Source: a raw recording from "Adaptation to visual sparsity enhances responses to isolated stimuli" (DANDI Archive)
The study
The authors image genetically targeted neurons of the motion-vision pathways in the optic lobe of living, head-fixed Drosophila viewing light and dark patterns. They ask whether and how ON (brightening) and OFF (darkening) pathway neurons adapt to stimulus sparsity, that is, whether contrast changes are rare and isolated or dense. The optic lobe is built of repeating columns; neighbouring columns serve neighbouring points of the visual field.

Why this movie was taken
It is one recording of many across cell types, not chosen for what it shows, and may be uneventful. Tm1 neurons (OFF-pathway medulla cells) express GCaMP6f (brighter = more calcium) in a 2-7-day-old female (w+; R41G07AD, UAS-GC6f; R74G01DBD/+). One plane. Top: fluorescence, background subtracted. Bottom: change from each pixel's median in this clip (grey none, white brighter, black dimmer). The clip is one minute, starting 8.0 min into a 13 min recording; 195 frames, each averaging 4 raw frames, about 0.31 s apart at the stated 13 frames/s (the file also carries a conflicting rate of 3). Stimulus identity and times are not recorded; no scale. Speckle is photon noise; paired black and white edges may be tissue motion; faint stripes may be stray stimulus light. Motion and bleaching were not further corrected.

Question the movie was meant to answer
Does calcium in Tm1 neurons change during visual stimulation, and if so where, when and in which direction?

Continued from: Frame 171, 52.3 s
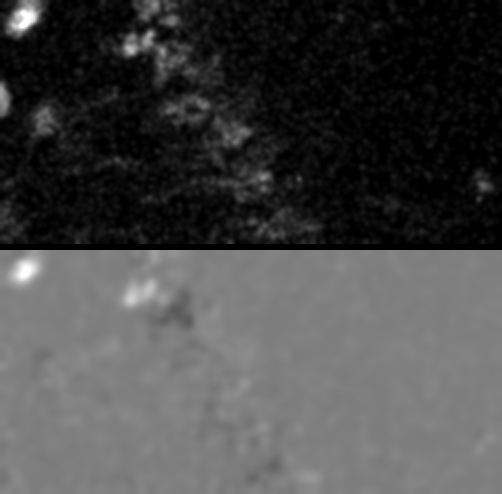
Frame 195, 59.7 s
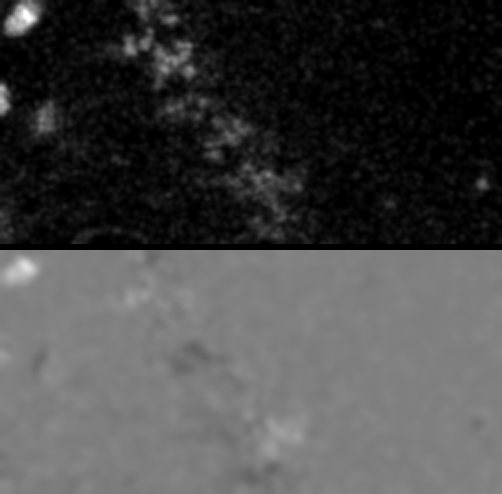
The Tm1 columns keep taking separate turns to the end of the minute, but large responses now come from fewer of them. The uppermost is strong at 53.5 s and again at 56.9 s, the lowest peaks at 54.8 s, the fifth doubles at 55.1 s and the third at 56.0 s, about half its best earlier rise. The fourth has stayed within about a third of its median since its large response at 42.2 s. Resting levels in these arbors have not fallen, so lost focus is unlikely; weaker local drive or adaptation could each explain it, and stimulus times are missing.

At 53.2 s a second compact profile, the arched neurite leaving it and the near edge of the fourth arbor brighten together, the neurite about fivefold, and again more weakly at 54.5 s. This probably shows calcium through one Tm1 cell body, its fibre and an arbor beside the fourth column, whose ring does not follow. Another neurite flashes separately at 53.5 and 54.8 s.

The presumed second-column cell body loses some excess by 56.9 s as its arbor quiets, then brightens after a weak arbor rise at 59.1 s.

The isolated profile peaks at 54.5 s with the patch between the fifth and sixth, but not at 59.1–59.4 s, when the arbor beside the sixth rises more than fourfold. The two sites are therefore probably different neurons.

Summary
Tm1 neurons carry darkening signals through the medulla, one cell per column. From other work, L2 input depolarises them, calcium enters, and acetylcholine release drives T5. Here a row of about seven arbor clusters, probably one synaptic layer, produced brief calcium transients throughout the minute. Some involved one column, such as the uppermost at 39.7 s. Others were shared: the uppermost, fifth and sixth at 4.0 s; the second to fourth at 16.3 s; nearly the whole row at 20.0 s; the uppermost, fourth and fifth at 28.3 s. Most rose within one or two frames and cleared within about 0.3–1 s, so entry was brief and removal fast, though GCaMP6f kinetics blur both; the fourth at 9.8–10.8 s and the lowest at 11.7–15.7 s stayed raised longer. Row-wide lulls came between bursts, as at 26.2–27.4 s. The third and fourth columns responded in either order, so separate local drive is likelier than a fixed lag. The uppermost and second kept responding strongly to the end, while the fourth gave no large response after 42.2 s and the third, fifth and sixth were weaker in the last 15 s. A presumed cell body brightened from 42.5 s, more slowly than its arbor.

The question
The movie answers partly. Tm1 calcium clearly changes: individual arbors rise to about two to five times their medians in place, at 4.0, 6.2, 14.8, 21.5, 28.3, 32.9, 35.7 and 41.8–42.8 s, while neighbours stay quiet or respond differently, which displacement or focus alone cannot explain. Most large changes are increases, followed by a return to rest. Dips, as in the third at 4.6 s and the second at 39.7 s, are smaller and are probably resting calcium below an active median, with some movement. Calcium changes mainly in the arbor row, but also in dimmer arbors beside it, in the isolated profile, and in two compact profiles that are probably cell bodies. Without stimulus identity or times, visual causation, OFF preference and adaptation to sparsity remain untested; the late weakening of several columns could be adaptation or weaker drive.

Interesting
1. The compact profile nearest the second column steps up with that arbor at 42.8, 45.2 and 51.4 s and follows no other arbor as well, but stays raised for seconds longer. It is probably that neuron's cell body, clearing calcium slowly. At 53.2 s a second compact profile brightened together with an arched neurite and an arbor edge beside the fourth column. Fairly sure of both signals, moderately of the links; single-cell labelling with fast volumetric imaging would test them.

2. The third arbor dips before large responses at 6.2 and 41.8 s, but not before those at 32.9, 35.7 and 36.9 s, and the earlier dip was shared with its neighbours. Tm1 terminals imaged elsewhere gave no calcium response to bright bars (PMC8371135), so rest is likelier than suppression. Low to moderate confidence; isolated ON and OFF steps with voltage imaging would separate them.

3. The isolated profile flashes at 9.2, 21.5, 25.8, 38.5, 46.5, 51.1 and 54.5 s together with a faint patch between the fifth and sixth arbors, and tracks that patch far better than any bright column. They may be two layers' branches of one Tm1 neuron partly in the plane. A different faint arbor, beside the sixth, rose about sevenfold its median at 38.5 s and again at 59.4 s, when the isolated profile stayed quiet. Simultaneous two-layer imaging with a calcium-insensitive red marker would decide.

